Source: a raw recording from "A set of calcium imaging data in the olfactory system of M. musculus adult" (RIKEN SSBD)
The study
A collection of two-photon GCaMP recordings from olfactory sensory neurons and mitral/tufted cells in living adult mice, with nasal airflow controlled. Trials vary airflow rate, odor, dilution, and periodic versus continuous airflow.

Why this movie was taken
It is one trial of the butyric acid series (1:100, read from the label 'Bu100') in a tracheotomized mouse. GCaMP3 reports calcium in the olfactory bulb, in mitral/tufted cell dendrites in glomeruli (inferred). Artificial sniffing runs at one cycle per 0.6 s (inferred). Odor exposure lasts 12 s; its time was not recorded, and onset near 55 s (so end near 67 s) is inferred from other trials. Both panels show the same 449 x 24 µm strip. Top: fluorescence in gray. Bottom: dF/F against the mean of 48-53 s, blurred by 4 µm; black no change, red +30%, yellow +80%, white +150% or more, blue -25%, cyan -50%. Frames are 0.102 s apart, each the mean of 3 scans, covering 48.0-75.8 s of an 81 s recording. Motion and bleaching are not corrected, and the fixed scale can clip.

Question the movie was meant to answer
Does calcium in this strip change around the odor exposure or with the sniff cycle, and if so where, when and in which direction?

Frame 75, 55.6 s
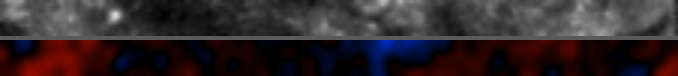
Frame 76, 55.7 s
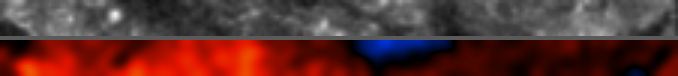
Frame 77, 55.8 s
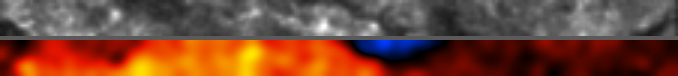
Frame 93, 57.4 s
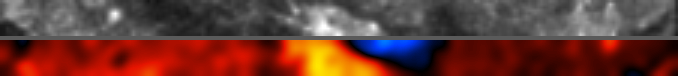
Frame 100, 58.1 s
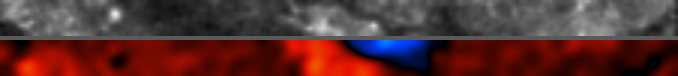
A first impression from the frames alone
An airflow-driven glomerulus is silenced during the odor and rebounds above its clean-air range at offset. In clean air these dendrites crest each 0.6 s. From about 55.6 s they sit 20-30% low with almost no beat. Within about 0.3 s at 67.6-67.9 s they rise to about 30% above the mean. The second post-odor crest (68.5 s, about 35%) is at least as large as the first, then crests drain to the mean by about 71 s. Tissue position is steady during the reversal, and displacement cannot remove a rhythm. Inference: odor-evoked inhibition, or loss of sensory drive, followed by rebound. Lateral inhibition with rebound and simple return of airflow drive predict different post-offset crests: an overshoot lasting 2-3 s needs more than returning airflow, such as recovery from depression or adaptation while drive was absent. Odor suppression of mitral/tufted calcium is known; abolition of an airflow beat with overshoot is the less ordinary part.

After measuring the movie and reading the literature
Odor silences an airflow-driven glomerulus, which then rebounds
In one recording from a mouse olfactory bulb, a spot that pulses with every puff of clean air went dim and nearly stopped pulsing when an odor came on, then flared above its normal level for about two seconds after the odor ended.

This is one patch in one trial, and the tests that would establish cause (air-only trials, repeats, sensory-axon imaging) could not be run. Within that limit, the first reader's observation holds.

A glomerulus-like patch in mid-strip pulses with each artificial sniff in clean air. I chose it only by its dimming early in the odor, so its later rise was not selected for. Before odor it pulsed every 0.6 s with amplitude 0.16. Early in odor the level fell by a third and the pulse to 0.02-0.03. At 67.6-67.9 s it climbed from -0.17 to +0.48. Three of the next six crests exceeded the largest of 12 clean-air crests, four cycle means exceeded every clean-air cycle mean, and 96 of 104 pixels exceeded their own pre-odor maximum.

Movement does not explain it: the tissue shifted by about half a pixel after odor onset and stayed there, and simulated shifts of that size change the patch by 3% at most. Frame averaging blurs timing equally in all epochs, and the strip shows only part of the patch.

Three details modify the first reading. The pulse was nearly absent only for the first seconds, recovering to about half size. The remaining pulse was late in 17 of 17 odor cycles, by about 0.1-0.15 s, and in none before or after. Neighbor scatter does not produce this, but two excited regions were also delayed, by less, and the exact size depends on the fitted period. Finally, the flare raised the average level; the pulses were no larger than before.

The best explanation is circuit inhibition followed by rebound. Suppression appears as neighbors light up, eases as they decline, and ends as they shut off. That is correlation; inhibition itself is untested. Against it, glutamate imaging found mitral/tufted suppression nearly always mirrored in its input (PMC8059884), and the neighbor's dip below baseline outlasts the rebound. The first reader is right that simple return of airflow drive cannot overshoot, but overshoot does not distinguish lateral inhibition from recovery of an adapted input. A response to dilute odor during washout is also possible.

The phenomenon is largely known. PMC3578271 describes odor-inhibited cells and glomeruli, complete block of firing, and rebound above baseline in four of seven cells. What I did not find in print is an airflow pulse followed through loss, delay and return in presumed mitral/tufted dendrites. The likely source paper, on mechanosensory phase coding, could not be opened and may show it.

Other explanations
1. Reduced sensory drive (odor inhibits this glomerulus's sensory neurons, or presynaptic inhibition), overshoot from recovery of an adapted input. ~33%. For: PMC8059884; inhibitory responses in OSN glomeruli (PMC7335155). Against: a purely scaled drive would not delay the beat, though altered receptor kinetics could. Not testable here.
2. Simple return of airflow drive, no rebound. <5%. Against: first 4 of 4 post-offset cycle means above all 12 clean-air cycle means.
3. Overshoot is a low-dose odor response during washout. ~8%. For: PMC6597857 ascribes small post-odor transients to incomplete clearance. Against: no matching transient at onset, neighbors shut off at once. Clearance not measured.
4. Motion, focus, clipping, color scale, averaging. ~2%. Against: steady shift, simulated shifts too small, panels agree, beat returns while tissue is still displaced. Slow axial drift may contribute to late levels.
5. Scatter from neighbors. It cannot darken the ROI or raise it as neighbors fall. For the late residual beat: subtracting 2-20% of neighbor change leaves it late (0.31-0.35 s), and a positive mix of own (0.168 s) and neighbor (0.252 s) beats cannot reach 0.309 s. At 0.2 the early-odor beat is near noise, so early phase is less secure.

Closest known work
PMC3578271 (Homma et al. 2013; opened, passages read): nearest. Odor-INHIBITED juxtaglomerular cells, median 88% fall in firing or complete block, quick resumption at offset, rebound spiking above prestimulus level in 4 of 7; INHIBITED glomerular neuropil in 11% of 91 responding glomerular regions. Same: suppression with offset rebound, and inhibited glomeruli. Differs: dye-loaded cells, free breathing; no airflow beat or residual-beat delay in the passages read. Left as new: following the airflow beat itself through loss, delay and return in (inferred) mitral/tufted dendrites, in one trial.
PMC8059884 (opened, passages read): MT suppression nearly always with glutamate suppression; pure suppression in 7.2% (54/748) of pairs; rebound found only in a reference title.
PMC6597857 (opened, passages read): inhalation-linked suppression, clean-air responses in some superficial tufted cells, post-odor transients ascribed to incomplete clearance; no rebound passage found.
PMC13116878 (opened, passages read): glomerulus-specific basal activity, partly airflow-driven, allowing graded decreases to odor.
PMC6397952 (opened, passages read): MT cells signalling concentration decrements; OFF-like coding.
PMC7335155 (opened, passages read): inhibitory responses in OSN glomeruli, antagonism.
PMC7378796 (search hit, not opened): sniff-locking of OSNs and projection neurons.

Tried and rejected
Motion (registration, simulated shifts, raw versus corrected, sniff-frequency motion): rejected. Clipping: rejected. Neighbor bleed-through as source of the late beat: rejected for late odor by subtraction and phase limits; early-odor phase less secure. Period choice: the late-odor delay is 0.10-0.18 s for periods 0.6013-0.5975 s, so its size, not its presence, depends on the period. Enlarged beats in the rebound: not supported. Delay as unique to the suppressed patch: not supported. Spatial correlation of suppression with rebound over cols 100-155: r = 0.07, no support; the neighbors' decaying response confounds it. Exponential decay fit (tau 2.8 s, floor -0.15): poorly constrained, not used. Rebound phase: only 2 cycles, not used.
Could processing produce it? Averaging 3 scans per 0.102 s frame leaves about 6 frames per sniff, limiting timing and slightly damping beats equally in all epochs. The strip cuts the patch at its top edge, so the whole glomerulus is unseen. Blur affects only the color panel; the gray panel agrees. The gray black level and the un-subtracted offset make absolute percentages uncertain (gray is ~1.8 times dF/F), but not comparisons with clean air.

